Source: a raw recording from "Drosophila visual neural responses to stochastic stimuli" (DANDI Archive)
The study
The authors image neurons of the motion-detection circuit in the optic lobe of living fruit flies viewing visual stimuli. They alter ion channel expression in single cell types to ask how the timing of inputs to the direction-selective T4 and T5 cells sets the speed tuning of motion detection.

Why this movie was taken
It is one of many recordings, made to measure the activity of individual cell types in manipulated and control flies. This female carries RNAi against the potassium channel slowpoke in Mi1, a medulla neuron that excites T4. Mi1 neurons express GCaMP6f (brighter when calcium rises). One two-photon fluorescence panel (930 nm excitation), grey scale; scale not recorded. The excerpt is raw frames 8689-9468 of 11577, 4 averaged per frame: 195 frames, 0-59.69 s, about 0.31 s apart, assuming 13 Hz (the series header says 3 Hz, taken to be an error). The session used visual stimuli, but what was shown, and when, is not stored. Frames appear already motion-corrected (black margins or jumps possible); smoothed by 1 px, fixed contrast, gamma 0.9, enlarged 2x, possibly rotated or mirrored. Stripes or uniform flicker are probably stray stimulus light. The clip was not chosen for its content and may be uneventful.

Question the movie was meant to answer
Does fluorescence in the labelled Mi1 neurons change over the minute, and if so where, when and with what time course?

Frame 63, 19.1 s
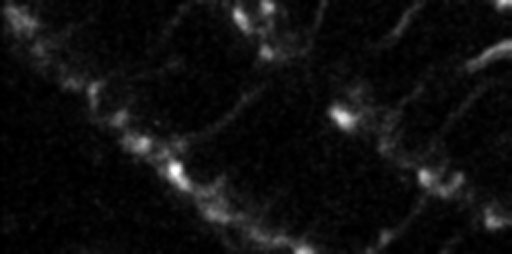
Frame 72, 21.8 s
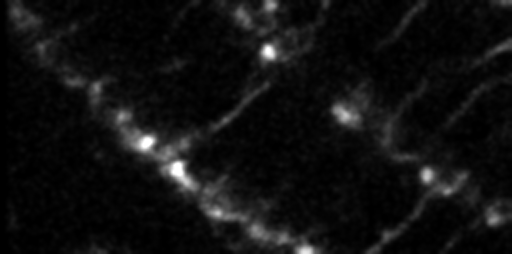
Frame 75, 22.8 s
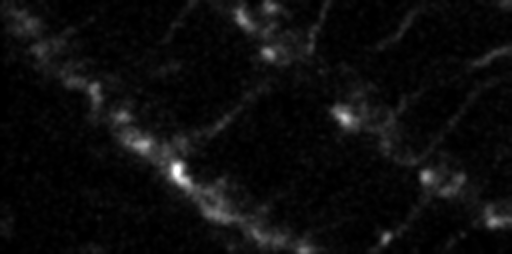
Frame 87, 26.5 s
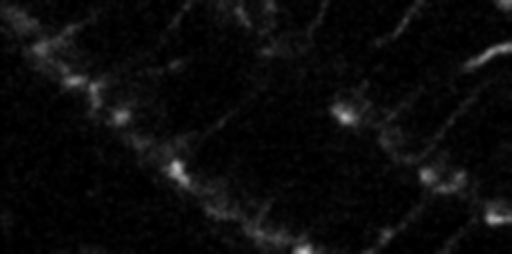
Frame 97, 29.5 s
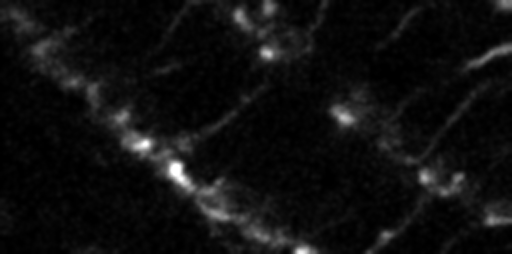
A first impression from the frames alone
Possible 20 s super-cycle: every second onset recruits the arbors in a different order. In the frames, the onsets near 18.5, 38.8 and 58.8 s share one pattern. The upper M5 varicosities are already bright while the lower swelling and connecting neurite are still weak (19.1, 38.8-39.1, 59.1 s). At the intervening onsets near 28.6 and 48.6-49.2 s the lower swelling is not left behind in this way, and at 28.6 s it steps up with the terminals before the upper varicosities fully join. The clear leads are therefore 20 s apart, while the main cycle is about 10 s. My notes listed these times without seeing the alternation. Inference: two stimulus conditions may alternate (for example direction, contrast or position), with different subsets of Mi1 columns driven first. Alternatives are a depth shift that recurs every second cycle and chance, since there are only three clear leads. The first onset (9.2 s) is intermediate. At 13 Hz, a 10 s cycle is 32.5 averaged frames, so the sampling phase would also alternate each cycle. That shifts timing by only about 0.15 s, less than the reported lead.

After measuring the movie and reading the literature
Fly neurons respond every 10 s; 20-s alternation unproven
In one fly, one part of a visual layer brightened about a second before its neighbour at five of six response starts, so the proposed change of order at every second start is not supported, although a difference in brightness at alternate starts remains undecided.

What could not be tested comes first: the stimulus is not stored, unaveraged frames of the whole recording were not available, cells were not traced, and the source paper could not be opened. Everything on order rests on six onsets in one fly.

Mi1 neurons in this slowpoke-RNAi fly brighten for about 5 s in every 10 s. All five other flies opened, control and RNAi, show a peak near 10 s, so this is almost certainly the stimulus schedule (inference). The first reader proposed a slower 20 s rhythm in which every second onset recruits the arbors in a different order.

The upper M5 varicosities do lead the lower swelling, but at 5 of 6 onsets, whatever threshold is used between 30 and 70% of the rise. The half-rise leads are 1.15, 1.49, 0.00, 1.18, 1.25 and at least 1.61 s. Two of the three supposedly non-leading onsets lead, as frames 29-30 and 159 show. At 48.6 s the upper spots were already partly raised, which weakens that case. Leads average longer at the reader's onsets, but mainly because of the single exception at 28.6 s (p 0.05-0.35).

An amplitude difference survives. In the first second the upper spots exceed the swelling by more at 18.6, 38.6 and 58.6 s, ranking perfectly by parity. That is the smallest p six onsets allow, it was noticed afterwards, and a shift test gives 0.056. Averaging four raw frames cannot make it: simulated identical cycles give at most 0.06 against 0.75. Regressing out outer neurites and lateral movement halves it to 0.42, still p 0.05. Against it, odd/even separates automatic regions no better than other groupings, here or in the other flies, and there is no 20 s peak or 20 s similarity. Injected alternations were reliably found only when large. It is undecided.

The simplest biology is that the arbors belong to different Mi1 cells. Beyond the shared cycle, the swelling fluctuates with its neurite and terminals (0.72-0.79), the upper spots with each other (0.83), and the groups only weakly together, though above chance (0.21, p 0.006). Which receptive fields or kinetics cause the offset is inferred, not tested. Right-hand arbors and outer neurites share the odd/even tendency, leaving room for a focus effect.

Mi1 transient-then-plateau responses in 10 s flash epochs are in print (PMC13211874). Only the offset between two spots in one fly is additional.

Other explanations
1. Two alternating stimulus conditions. For: rank-perfect amplitude split, surviving marker regression at p 0.05; R1, another right-hand arbor, goes the same way (p 0.028). Against: order does not alternate (5 of 6 onsets lead), no 20 s line, nothing clear in 0 of 5 other movies. The test is weak: an injected alternation of 0.7 was found 12.5% of the time, 1.2 in 86%, so a moderate one is not excluded. About 15%.
2. Focus or brain movement at onset. For: outer neurites show the tendency (ON1 p 0.034, N325 p 0.11), U1 residuals correlate with N325 at 0.51, and regressing markers removes nearly half the effect (0.75 to 0.42). Against: x-y shift changes at onset are under about 0.8 displayed px, M5 fine pattern similar across onsets (r 0.84-0.93; right M5 lower, 0.72-0.90), Lsw and neurite show no tendency. The markers contain GCaMP signal and are imperfect. About 15%, as a contributor.
3. Chance in six onsets, noticed after the fact. For: p sits at the minimum attainable, about 14 ROIs and several windows were tried, other groupings do as well. Favoured.
4. Four-frame averaging (32.5 frames a cycle). Simulated identical cycles give an odd/even difference of -0.03 to +0.06, against 0.75: excluded as the main cause.
5. Saturation: at most 161 of 130,048 pixels per frame; unlikely.

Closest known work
Nearest: PMC13211874 (opened, passages). GCaMP6f in Mi1, 5 s ON and 5 s OFF full-field flashes (10 s epoch); Mi1 gives a transient at light onset that decays to a plateau. Same: cell type, indicator, 10 s periodic drive, a transient-then-plateau shape like U. Different: C2 silencing instead of slowpoke RNAi; the passages read compare no neighbouring Mi1 arbors and no alternate epochs. Left as new: only the ~1 s onset offset between two M5 spots in one fly (5 of 6 onsets), probably different receptive fields, and an undecided amplitude alternation.
PMC8371135 (opened, passages): ternary noise of 5 degree bars for receptive fields of other medulla neurons and CT1. Same: random bars can drive neighbouring columns differently. Different: no Mi1 onset order in the passages read.
PMC5737883 (opened, passages): reverse-phi in T4/T5; background only.
PMC9474608 (source; could not be opened).

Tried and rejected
20 s spectral line: none specific to U or U-Lsw. Residual similarity at 20 s: about zero. ROI-wide 20 s power to neighbours: median 1.43 in main, 0.37-2.38 in the others. Sampling artefact: simulated and rejected. Depth-marker regression: halves but does not abolish the amplitude difference. Injection control: good power only for large alternations. Failed scripts were rerun. Not runnable: unaveraged frames, stimulus logs, cell tracing.

